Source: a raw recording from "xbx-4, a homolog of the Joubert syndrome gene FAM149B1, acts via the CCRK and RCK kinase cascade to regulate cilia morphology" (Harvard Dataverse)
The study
The authors study XBX-4, the worm homolog of the Joubert syndrome protein FAM149B1, in sensory cilia. The deposit holds GFP time-lapses of amphid, phasmid and AWA cilia in wild type and dyf-18 mutants, with kymographs and particle velocity measurements.

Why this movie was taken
It is one of many recordings made to look for and measure movement of tagged XBX-4 in cilia; the collection includes recordings used for kymographs and others filed as not moving or discarded, and which this is is not stated. It shows a live dyf-18 mutant head (DYF-18 is the CCRK kinase), imaged at the amphid cilia. Grey is XBX-4::GFP, from the xbx-4 promoter (inferred from the file name); dendrites and autofluorescence may also appear. Single plane, one channel, 0.133 µm per pixel; 63 frames 0.302 s apart (0 to 18.7 s), each the mean of three raw frames. Smoothed, gamma 0.5, no bleach correction; bright spots may clip. No stimulus is recorded; age, immobilisation and orientation are unknown. Probably motion-aligned, so shifting black borders and whole-image jumps may be artefacts.

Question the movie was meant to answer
Where is XBX-4::GFP in dyf-18 mutant amphid cilia, and does any of it move along them?

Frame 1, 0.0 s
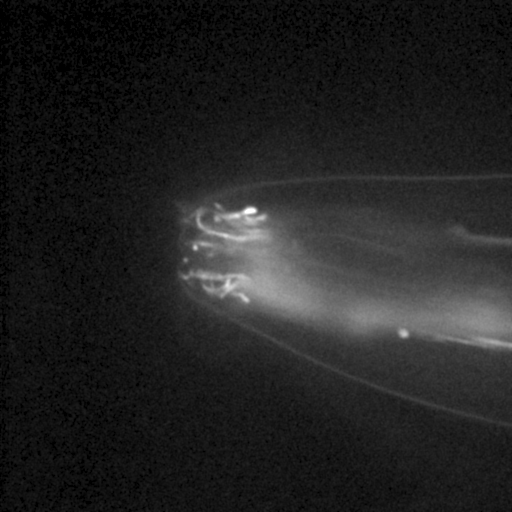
Amphid sensory neurons send dendrites to the nose, where each ends in a cilium that samples the environment; many of these cilia normally run nearly straight, bundled in a channel formed by sheath and socket glia. A cilium makes no protein of its own, so it depends on intraflagellar transport (IFT): in wild-type worms, kinesin-II and OSM-3 carry cargo to the tip and dynein returns it. Other work shows that the kinase DYF-18, acting with DYF-5, restrains cilium length and shapes motor use and axonemal microtubules. This recording asks whether XBX-4::GFP still enters cilia without DYF-18, and whether any rides along them.

XBX-4::GFP is already enriched in the nose-tip processes, most likely the two amphid bundles and perhaps some neighbouring cilia. Several bend, hook or cross instead of running parallel, suggesting disturbed ciliary architecture, though head tilt and the lack of a wild type here limit that reading. One bright swelling near the base of a bundle may be accumulated protein or overlapping cilia. Behind the cilia, XBX-4::GFP probably also fills dendrites, sharp where in focus and hazy elsewhere. A compact spot lies in line with one dendrite and could be cargo, a varicosity or an autofluorescent granule. One frame cannot show transport.

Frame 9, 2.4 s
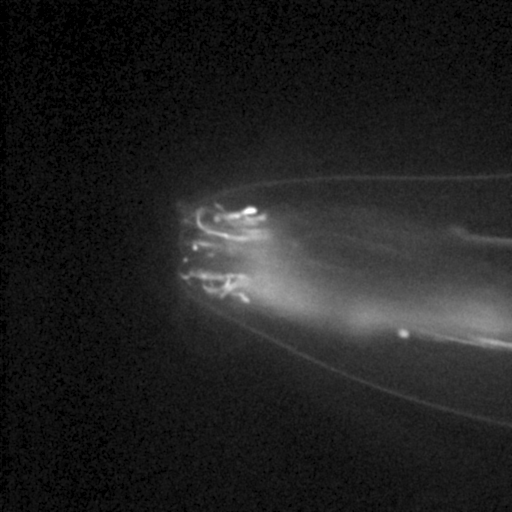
XBX-4::GFP keeps essentially the same distribution over these 2.4 s. The hooked and crossing cilia hold their shapes, and the bright swelling at the base of one bundle stays put without visibly growing, shrinking or shedding material, so most of the bright signal probably belongs to a pool that is slow, anchored or evenly replenished.

In wild-type amphid cilia, IFT trains travel at roughly 0.5 to 1.3 µm/s, so a train could cover one to three micrometres in this time, a good part of a cilium about 7 µm long. No distinct particle can be followed doing so here, but that does not exclude transport: faint trains could be hidden by steady GFP or by overlapping, curved cilia, and a kymograph would be the better test.

The compact spot in line with the dendrite also stays still, which weakens the idea of actively moving cargo and favours a varicosity, an autofluorescent granule or paused cargo. Faint changes along the dendrites are no more than focus or noise would give.

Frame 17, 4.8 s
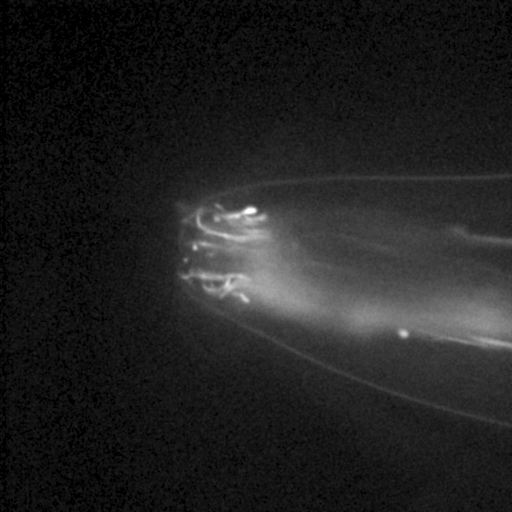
XBX-4::GFP still holds its place in the dyf-18 cilia, and no packet can be followed toward the tips or back. Over nearly five seconds, the basal swelling, the hooked cilia and the small bright points near the nose all keep their positions and relative brightness.

The steady shapes themselves are expected: worm sensory cilia lack the machinery for beating, so their bends are fixed architecture. The steady unevenness says more. In other cilia, small soluble proteins spread over micrometres within seconds, so XBX-4 gathered in the swelling is either bound there or simply fills a wider compartment, with molecules exchanging unseen. Without photobleaching, this recording cannot separate the two.

The spot beside the dendrite also remains still, making steadily moving dendritic cargo less likely still. Slight changes in dendrite sharpness probably reflect focus. Faint IFT-borne XBX-4 remains possible beneath the bright static pool.

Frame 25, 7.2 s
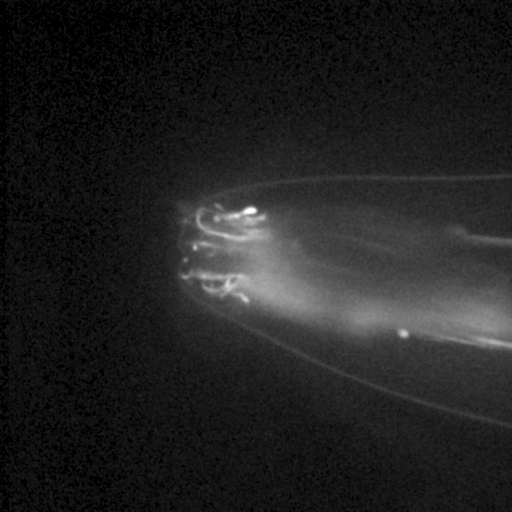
XBX-4::GFP stays where it was in the dyf-18 cilia, with no packet advancing or returning over this interval. The hook is the most useful place to look, because a long, fairly isolated stretch lies in focus, yet its signal stays smooth and steady. It need not be a single bent cilium, since a faint strand also runs from it toward the nose. Other work reports that without DYF-18, slow kinesin-II can run further toward the tip than in wild type. Even at its pace of about 0.5 µm/s, a train would have moved over 1 µm in these 2.4 s, enough to notice if it carried much XBX-4. Any moving fraction is therefore probably small or dim against the stationary signal, though sparse trains could still be missed.

The bright points near the nose also hold position, so they are more likely ciliary ends, bends seen end-on or fixed deposits than trains. A thin neurite in the mid-head, probably a dendrite, keeps its blunt end in the same place and only brightens slightly along its shaft, as a small focus change would do.

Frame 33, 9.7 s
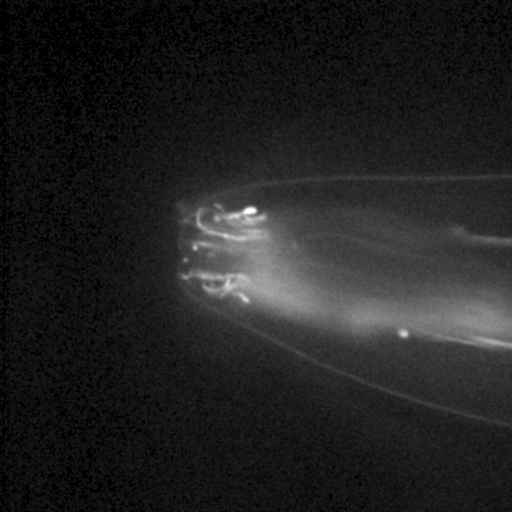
XBX-4::GFP stays in the same places in the dyf-18 cilia, and again no packet can be followed in either direction. The basal swelling, the hook and the points near the nose hold their positions, with only slight changes in brightness.

The accumulated time now makes this more informative. In wild-type amphid cilia, IFT trains enter every second or so, and a fast one could cross a whole cilium within these 9.7 s. If trains run normally here, several should have passed through the focused stretches, and one adding more than about a tenth to the resident signal should have stood out there; none did. Either trains carry little XBX-4 relative to the resident pool, or they are scarce in this mutant. Without a labelled IFT component, this movie cannot tell which. The dimmer outer ends near the nose are a weaker test.

The mid-head neurite keeps its length, so it shows no growth. The spot in line with the dendrite has stayed within a few hundredths of a micrometre since the start, so it is probably a varicosity or granule.

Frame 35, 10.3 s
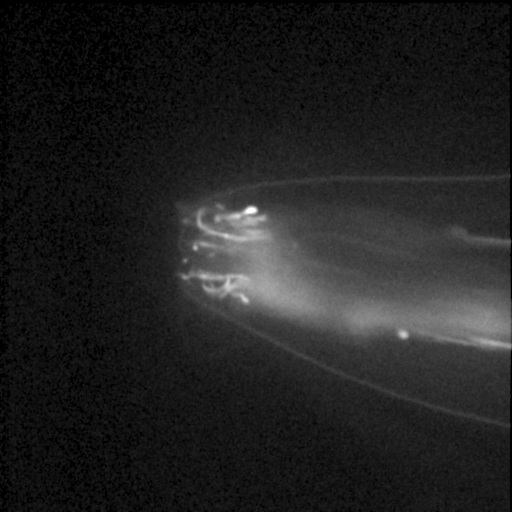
XBX-4::GFP did not visibly redistribute in the dyf-18 cilia over this 0.6 s: the hooks, crossings and basal swelling persist, and no packet separates from the resident signal. The interval is too short to add much, because even IFT at 0.5 to 1.3 µm/s would carry a train only about 0.3 to 0.8 µm, a shift easily lost against bright, steady protein.

Instead, the head tissue is starting to move. The swelling and the loop of the hook beside it shift back from the nose by about 0.1 µm, while the cilia of the other bundle hardly move. The compact spot shifts about 0.15 µm, mostly sideways, together with its dendrite, so it is not travelling along the neurite. The newly bowed image border shows that the alignment has changed too, so displacements this small should not be read as transport.

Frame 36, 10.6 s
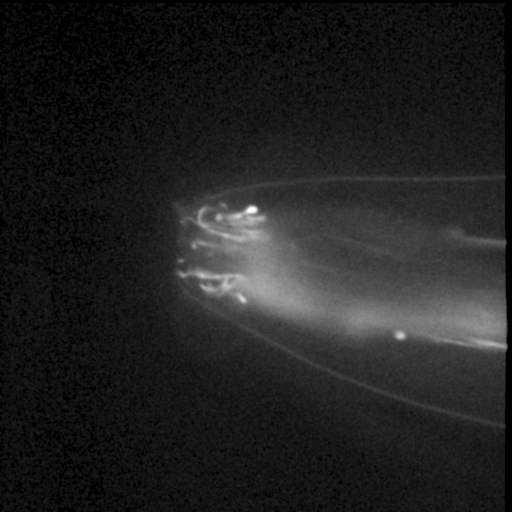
Tissue on one side of the nose is being pulled back, and the XBX-4::GFP-filled cilia ride with it. The basal swelling and the loop of the hook retreat by about 0.5 µm relative to the compact spot and its dendrites in 0.3 s. The alignment probably follows the bright swelling, so it shifts the whole picture noseward, image edge included, and the 0.3 to 0.4 µm forward shift of the spot and the opposite bundle is mostly artefact. A pull this fast, shared by several cilia at once, is more likely a brief contraction of head or pharyngeal muscle than motor transport, although no muscle is visible here.

IFT cargo would move relative to its own cilium, and no such particle is visible. This matters because IFT would advance a train only about 0.15 to 0.4 µm in 0.3 s, so tissue movement could imitate transport in a kymograph.

The hook is also starting to open: a thin process now leads from its lower limb toward the nose, and a point near the nose between the bundles loses about a third of its brightness. Both fit tissue tilting through the focal plane, not ciliary growth or XBX-4 leaving a tip.

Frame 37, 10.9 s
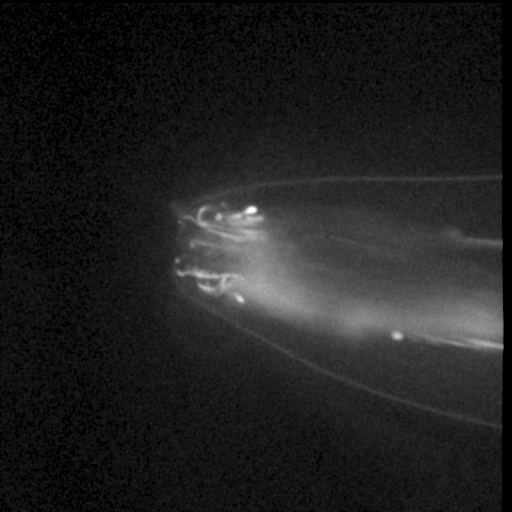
The tissue around the basal swelling keeps retreating, and what looked like one hooked cilium comes apart. The swelling and the loop of the hook fall back a further 0.4 µm relative to the compact spot, while the hook's lower limb separates from the loop by nearly 0.3 µm and runs on toward the nose as a thin, wavy process. At least two XBX-4::GFP-filled cilia therefore probably overlap here, one curled into the loop and one reaching the nose. The process could not have grown within 0.3 s; it more likely slid into focus and out from behind its neighbour.

In the bundle on the spot's side, the tips and bases appear to shift forward together by about 0.3 µm, keeping their bends and crossings, and the spot and its dendrite do the same. This is mainly the alignment holding the swelling still and shifting the picture, because the image edge moves with them. No XBX-4 packet separates from any cilium. Over 0.3 s this displacement is about what fast IFT would produce, so only movement measured relative to each cilium would count as transport.

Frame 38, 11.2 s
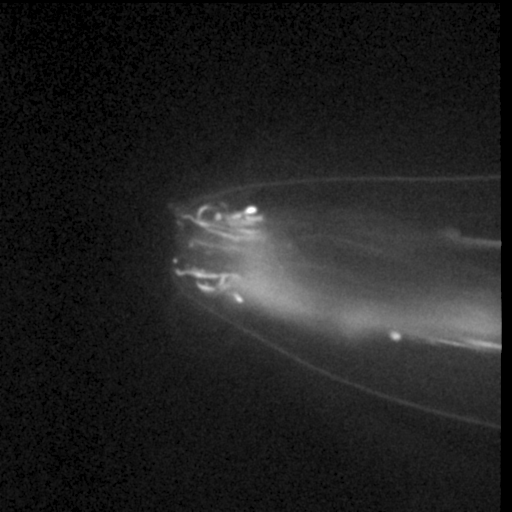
The head deformation is slowing, and XBX-4::GFP shows no transport of its own. The basal swelling falls back only about 0.15 µm more relative to the compact spot. The spot, its dendrite and the cilia on that side appear to shift noseward by 0.1 to 0.2 µm, but the image edge moves by a similar amount, so these structures have hardly moved on the camera. The alignment hides the real movement, which is mostly the swelling and its neighbours retreating from the nose, with the spot's side moving much less.

The loop and the nose-directed cilium now look like separate structures that cross near the base of the loop. The cilium stays in focus up to the nose, while the point between the bundles has faded to less than half its brightness at 9.7 s. Tissue tilting through a single plane would brighten one process and dim another in this way without XBX-4 moving along either. Cilia sliding through focus could also make a steady pool flicker like passing trains, a caution for any kymograph here.

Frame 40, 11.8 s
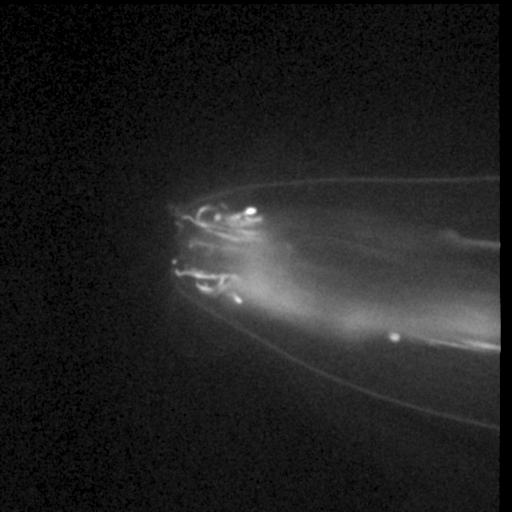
The head deformation has reached its peak, with XBX-4::GFP still showing no movement of its own in the dyf-18 cilia. The basal swelling now lies about 1.3 µm further back relative to the compact spot than at 9.7 s, and about 1.5 µm further back relative to a point at the nose. It retreats less than 0.1 µm more over this 0.6 s. The cilia, the spot, both visible dendrites and the body outline shift by only about 0.1 to 0.2 µm, much of it with the image edge. The other bundle has moved far less than the swelling relative to the spot, so the tissue is strained unevenly from side to side, as a local muscle pull could do.

The cilium leading from the former hook to the nose is at its clearest, distinct from the loop beside it. The swelling has lost nearly a fifth of its signal since 9.7 s, but nothing is seen leaving it, so part of it has more likely tilted out of the plane than been exported. A train at IFT speeds would have gained 0.3 to 0.8 µm on its own cilium, although a dim one would still be hard to see.

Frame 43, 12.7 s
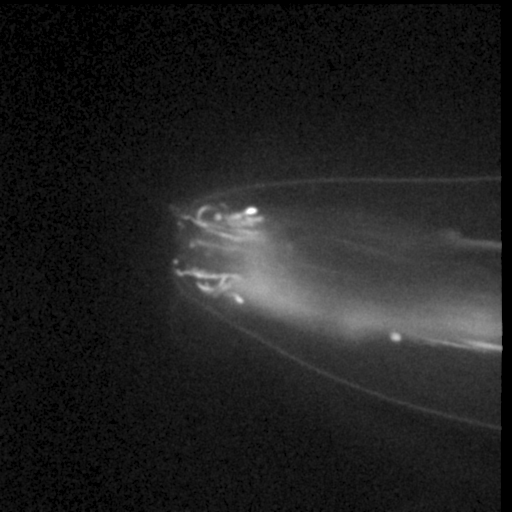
The deformed head tissue is beginning to relax, and XBX-4::GFP still shows no motion of its own in the dyf-18 cilia. The basal swelling recovers about 0.1 µm of its 1.3 µm retreat relative to the compact spot. The spot, its dendrite and the cilia on that side appear to slip back from the nose by about 0.15 to 0.2 µm, largely because the alignment is still following the swelling, and the image edge moves with them. A slow return after a quick pull is what muscle relaxation or elastic recoil would give.

Over 0.9 s, a train at IFT speeds would have gained about 0.45 to 1.2 µm on its own cilium, yet no packet separates from the nose-directed cilium or the swelling.

The loop and the nose-directed cilium remain separate, and the faint process between the two bundles is slightly clearer. A slight focal shift through neighbouring processes explains this more simply than XBX-4 arriving.

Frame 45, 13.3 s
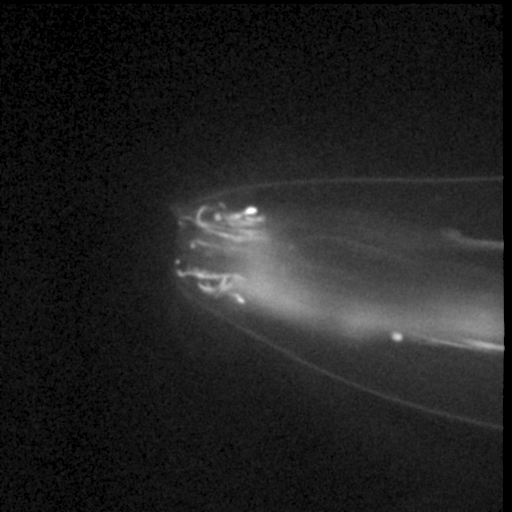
XBX-4::GFP still shows no transport of its own in the dyf-18 cilia, while the head tissue continues to return toward its resting shape. The basal swelling recovers another 0.2 µm relative to the compact spot. The spot, its dendrite and the cilia on that side appear to slip back from the nose by about 0.2 µm with the image edge, mostly because the alignment holds the swelling still.

Beside the swelling, the thin process running from the former hook to the nose loses about a third of its contrast, and the lower limb is again easier to follow into the loop. The other bends are unchanged, so these are probably two overlapping cilia being brought back into line at a slightly different depth, not one cilium bending or XBX-4 draining from its tip. Apparent connections between these crossing cilia are therefore unreliable, as would be any kymograph traced through them. The faint mid-head fibre keeps about the same length and brightness within noise, so nothing suggests protein filling it.

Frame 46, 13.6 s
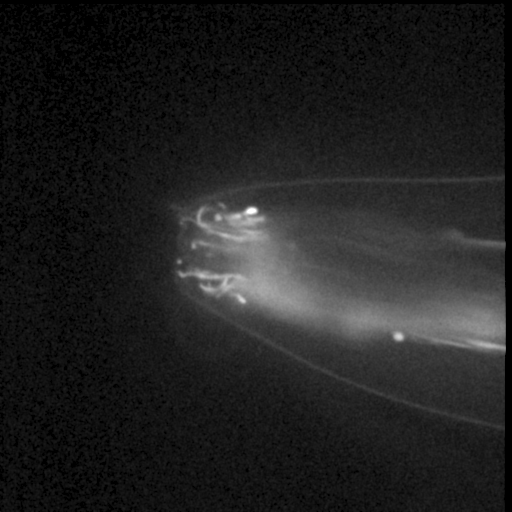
XBX-4::GFP still shows no transport of its own in the dyf-18 cilia, while the tissue on the swelling's side moves back toward the nose. The swelling regains about 0.1 µm relative to the compact spot. The spot, its dendrite and the mid-head shaft appear to slip about 0.2 µm away from the nose with the image edge, because the alignment follows the swelling.

The thin process reaching from the former hook to the nose has faded to the faint level it had before the movement, and the lower limb and loop again look almost continuous. Their smooth rejoining as the tissue relaxes supports two overlapping cilia, and shows how easily this pair could pass for a single hooked one. Nothing separates from the swelling or from either cilium.

The mid-head neurite keeps its blunt end, set slightly to one side of its shaft, and the faint fibre beside it has not measurably changed, so neither process is filling or emptying.

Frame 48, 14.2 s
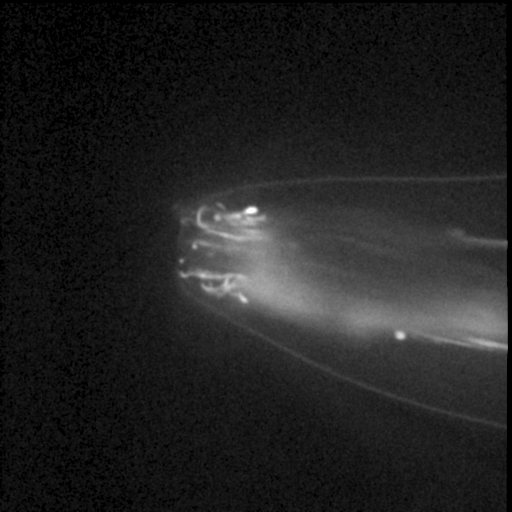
XBX-4::GFP still shows no movement of its own in the dyf-18 cilia, while the tissue continues to relax. The basal swelling recovers nearly 0.3 µm relative to the compact spot over this 0.6 s, leaving less than half of its full retreat. The spot, its dendrite, the mid-head shaft and the cilia on the spot's side appear to slip 0.2 to 0.3 µm away from the nose, nearly matching the image edge, because the alignment holds the swelling still. Nothing separates from the swelling or the hook, although 0.6 s is short for catching a dim train. The point near the nose between the bundles brightens by about a fifth as it comes back into focus.

Behind the spot, two dendritic strands, one thin and one thicker, meet at a shallow angle. Amphid dendrites are known to run together in a bundle, so these are probably neighbouring neurites rather than one dendrite branching. The spot could belong to either, or to neither.

The offset, blunt end of the mid-head neurite persists, so it is a stable structure, best explained by a bend or an overlapping process.

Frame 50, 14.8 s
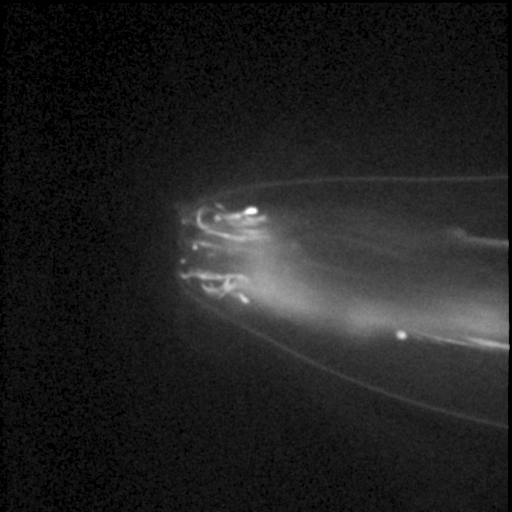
XBX-4::GFP still shows no movement of its own in the dyf-18 cilia, and the head tissue is still returning. The basal swelling regains almost 0.2 µm relative to the compact spot. The spot, the two strands behind it and the cilia on that side appear to slip 0.1 to 0.2 µm further from the nose, as the image edge does, because the alignment follows the swelling. The loop and lower limb look like one hook again, and no packet separates from either structure.

The two dendritic strands keep their shallow angle and their contrast in thickness, which supports neighbouring neurites over a passing bulge of cargo.

Between the bundles, the small point near the nose keeps brightening, to about four fifths of its level at 9.7 s, and stands out from the faint process behind it. It dimmed and returned with the tissue movement, so it is probably a ciliary tip or bend that left the focal plane and came back. Its apparent separation from its shaft should not be read as a particle released from a cilium.

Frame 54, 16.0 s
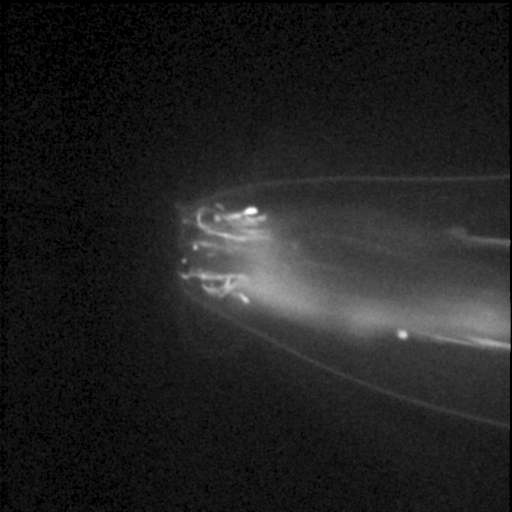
XBX-4::GFP keeps its arrangement in the dyf-18 cilia for another 1.2 s. At IFT speeds a train would have gained about 0.6 to 1.6 µm on its own cilium, yet the hook stays smooth, nothing leaves the basal swelling, and the crossings in the other bundle are unchanged. The head tissue has nearly finished relaxing: the swelling recovers a little under 0.2 µm relative to the spot, leaving about a fifth of its full retreat, and the alignment drift that followed it has slowed.

The spot now offers a stronger test of dendritic traffic. In other worm sensory neurons, vesicles bound for the cilium can run along dendrites at around 1 µm/s or faster, enough to cover more than 10 µm during this recording. This spot has kept its place relative to the strands throughout, so it is not running cargo, though a long pause remains possible. It also rode through the tissue movement with its dendrite, as a fixed structure would.

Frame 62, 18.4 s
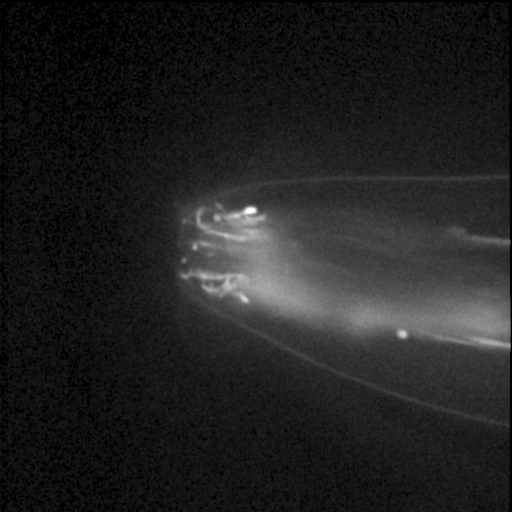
XBX-4::GFP remains in place in the dyf-18 cilia over these 2.4 s, long enough for an IFT train to gain about 1 to 3 µm. The hook stays smooth, the points near the nose neither advance nor retreat, and nothing leaves the basal swelling. The spot and its two strands hold still, and the head tissue is almost back to its earlier shape.

In other work, worm XBX-4 acts on DYF-18 to shape sensory cilia [PMC9391949], and mammalian CCRK works with its partner BROMI in turning IFT around at the ciliary tip [PMC8500422]. If the mutation removes DYF-18 function, XBX-4 evidently does not strictly need that kinase to reach cilia, since it is present along them here. Whether it would ride trains with DYF-18 present requires matched wild type.

XBX-4 is therefore probably mostly resident in these cilia, bound or exchanging unseen. The gamma setting compresses contrast on bright cilia, so a small moving fraction remains possible.

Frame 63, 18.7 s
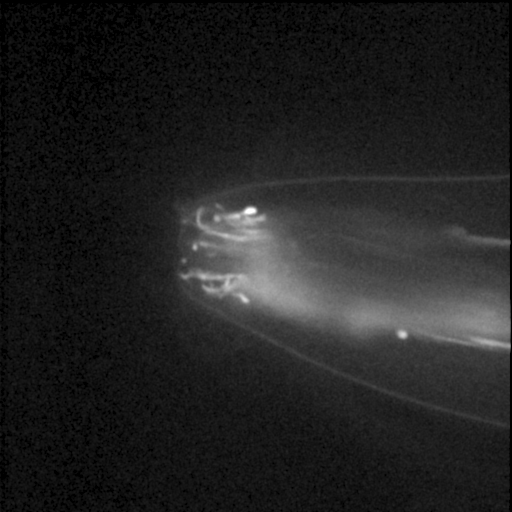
XBX-4::GFP stays where it was in the dyf-18 cilia over these last 0.3 s: the hook, the points near the nose and the basal swelling keep their places and relative brightness. An IFT train would have advanced only about 0.15 to 0.4 µm, so this interval alone is a weak test.

The head tissue has almost recovered from its brief deformation. The swelling lies within about 0.2 µm of its starting position relative to the compact spot, and the loop and lower limb again pass for one hooked cilium. Such a full return, without any lasting change in where XBX-4 sits, fits an elastic movement of the tissue, not remodelling of the cilia. The faint mid-head fibre and the dendritic strands show no change beyond noise.

Across the whole recording, XBX-4 is present in these mutant cilia, with no movement along them that can be followed. That is not proof of absence: matched wild type, a labelled IFT component and brighter, better-isolated cilia would be needed to tell immobile XBX-4 from sparse or dim transport.

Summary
Amphid sensory neurons send dendrites to the nose, where their cilia rely on imported protein and normally on IFT motors running along the axoneme. In this dyf-18 mutant, XBX-4::GFP is concentrated in both groups of nose-tip cilia, with hazier signal, probably including dendrites, behind them. Many cilia look curved or crossed. From 0 to 9.7 s the pattern barely changes: one bundle keeps a bright basal swelling, and a compact spot stays in line with a dendrite.

From about 10.3 s the tissue around the swelling is pulled back from the nose. By 11.8 s the swelling lies about 1.3 µm further back relative to the spot, and about 1.5 µm relative to a point at the nose; most of this happens between 10.3 and 11.2 s. It then relaxes over several seconds, reaching within about 0.2 µm of its start by 18.7 s. The alignment follows the swelling, so in the movie the swelling seems still and the rest of the head seems to slide toward the nose and back. During the pull the apparent hook separates into a loop and a second cilium running to the nose, and a point near the nose fades to less than half its brightness before returning. A brief muscle contraction is the likeliest cause, but no muscle is visible, and local warping by the alignment cannot be fully excluded.

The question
The movie answers this partly. Location is fairly clear: XBX-4::GFP is in the nose-tip cilia, including long stretches toward their ends, and is bright near one bundle's base. The 0.0, 9.7 and 18.7 s frames show this. Precise compartments are uncertain without membrane or transition-zone markers.

No movement along cilia can be followed. The best evidence is the stable period from 0 to 9.7 s, when a train adding more than about a tenth to the resident signal should have been visible on the focused stretches; the dimmer outer ends are a weaker test, and 14.8 to 18.4 s adds some support. From about 10.3 to 14.2 s, tissue displacement and changing overlap could imitate or hide transport. Dim or sparse trains remain possible. Another dyf-18 animal in the same deposit also has curled nose cilia, whereas a wild-type one shows more compact bundles. Brightness and orientation differ between these recordings, so no effect of DYF-18 loss on XBX-4 can be inferred.

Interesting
1. The hooked cilium is probably at least two overlapping cilia. Between about 10.6 and 13 s a curled loop and a separate cilium reaching the nose can be told apart, and they merge again by about 14 s. This changes both the apparent mutant shape and any kymograph path. Confidence is fairly high that two processes exist, lower on which base belongs to which. Fast z-stacks with cilia labelled in single neurons would test it.

2. One bundle has a bright basal swelling without an obvious counterpart in the other. It could be a widened ciliary base, bound XBX-4 or overlapping cilia. It lost nearly a fifth of its signal at the peak of the tissue movement and mostly regained it, as a focus change would give. Transition-zone and membrane markers, photobleaching and many animals, with matched wild type, would separate the possibilities.

3. The compact spot stays in line with the dendritic strands from 0 to 18.7 s, shifting with them. It could be a varicosity, stalled cargo or an autofluorescent granule. I am confident it is not steadily moving, but not of its identity. Untagged controls, a dendrite membrane marker and longer recordings would help.

4. The nose tissue deformed unevenly: the swelling's side retreated over 1 µm relative to the spot, the other bundle only about 0.3 µm. A muscle marker, or the unaligned recording, would show whether head or pharyngeal muscle caused it.

